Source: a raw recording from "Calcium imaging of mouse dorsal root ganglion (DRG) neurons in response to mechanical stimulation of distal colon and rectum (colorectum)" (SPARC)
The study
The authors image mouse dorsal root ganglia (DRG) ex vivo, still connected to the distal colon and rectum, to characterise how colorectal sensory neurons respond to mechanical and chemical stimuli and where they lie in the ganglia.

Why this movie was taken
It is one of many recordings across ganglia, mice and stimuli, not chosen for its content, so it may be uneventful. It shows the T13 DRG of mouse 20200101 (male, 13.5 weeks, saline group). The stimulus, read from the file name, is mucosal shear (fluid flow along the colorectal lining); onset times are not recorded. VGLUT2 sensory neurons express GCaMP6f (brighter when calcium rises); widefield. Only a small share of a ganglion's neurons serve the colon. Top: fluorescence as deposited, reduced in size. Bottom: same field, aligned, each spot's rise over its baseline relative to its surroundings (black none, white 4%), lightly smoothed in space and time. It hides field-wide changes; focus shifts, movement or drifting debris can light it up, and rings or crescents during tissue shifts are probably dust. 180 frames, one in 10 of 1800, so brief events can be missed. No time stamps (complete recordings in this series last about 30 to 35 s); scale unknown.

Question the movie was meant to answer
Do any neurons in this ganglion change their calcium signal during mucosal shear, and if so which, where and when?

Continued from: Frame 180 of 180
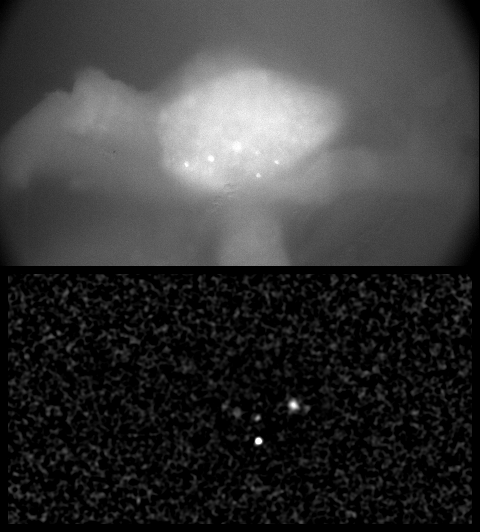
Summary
Colonic sensory neurons have their somata in ganglia such as this one. Mucosal flow can deform their endings and trigger spikes, which admit calcium at the soma and brighten GCaMP6f. Times assume a 30–35 s recording. Most of the ganglion stayed quiet. Early on, the upper-left neuron (peak at frames 10–11, about 2 s) and the right-of-centre neuron (peak at 15–17, about 3 s) gave strong, staggered transients that were largely over by frame 45. The left-of-centre neuron held a small rise over frames 36–107. The right-margin neuron rose from frame 55, was strongest near 70, fell back but stayed partly raised to about 110, and returned from about 169.

Two small bodies near the lower margin brightened in steps and stayed bright: lower-right (frames 10–15) and lower-left (34–44). Other compact sources there gave strong late signals: one beside the low-centre soma (111–142, after weaker episodes at 13–31, 71–83 and 91–107), one above the lower-left body (131–147), and one below the first (143 to the end, after a faint episode at 31–44). A larger right-half neuron, between right-of-centre and right-margin, climbed from frame 153 and was still high at 180. A soft upper-left cell seen after frame 100 is not the early one; it changes in step with the low-centre soma, so focus probably explains both.

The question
The movie answers this partly. Some neurons probably changed their calcium. The best soma-like cases are the upper-left, right-of-centre, right-margin and right-half neurons; left-of-centre is weaker. The compact sources changed more in raw fluorescence, but a tiny bright body moving into focus is harder to exclude. Whether shear caused any of them is not answered: the onset is unrecorded, no pre-stimulus period can be identified, and onsets were scattered. A recording of the same focal plane, probably during distension, shows about as many sources, also at scattered times, and the right-of-centre, right-margin and lower-right positions are active there too. That argues against a shear-specific pattern, though muscular-mucosal afferents respond to both stimuli (PMC6513768). Colorectal mucosal afferents are usually silent at rest and answer light stroking with a brief burst (PMC6288476), unlike these slow, multi-second rises. Spontaneous firing explains the pattern at least as well, and only one frame in ten was seen.

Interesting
1. The compact sources near the lower margin activate in turn, and two revisit exactly the same spot. That makes drifting particles unlikely and small-diameter neurons or other small cells more likely. Confidence is moderate. Confocal stacks with soma-size markers, and repeated trials, would test this.

2. The lower-left body rises from about 5% to 22% above its surroundings and the lower-right from about 8% to 20%, while a bright soma between them stays constant. The rise map nearly hides both steps, probably because its baseline includes the bright period. A lasting calcium rise fits better than general refocusing, but one small body changing depth remains possible. In the same-plane distension recording the lower-left body is not bright and the lower-right one switches on only late, so their brightness is not permanent. Traces with an early baseline and a calcium-insensitive red marker would decide.

3. Some neurons hold calcium for seconds (right-margin, right-half) while others flare and fade (upper-left, right-of-centre). This could reflect tonic and intermittent firing, or slow calcium release from stores. I am moderately sure the time courses differ, but not why. Simultaneous patch or nerve recording, colonic retrograde labelling and timed shear with no-flow controls would test firing and shear sensitivity; store blockers would test release.

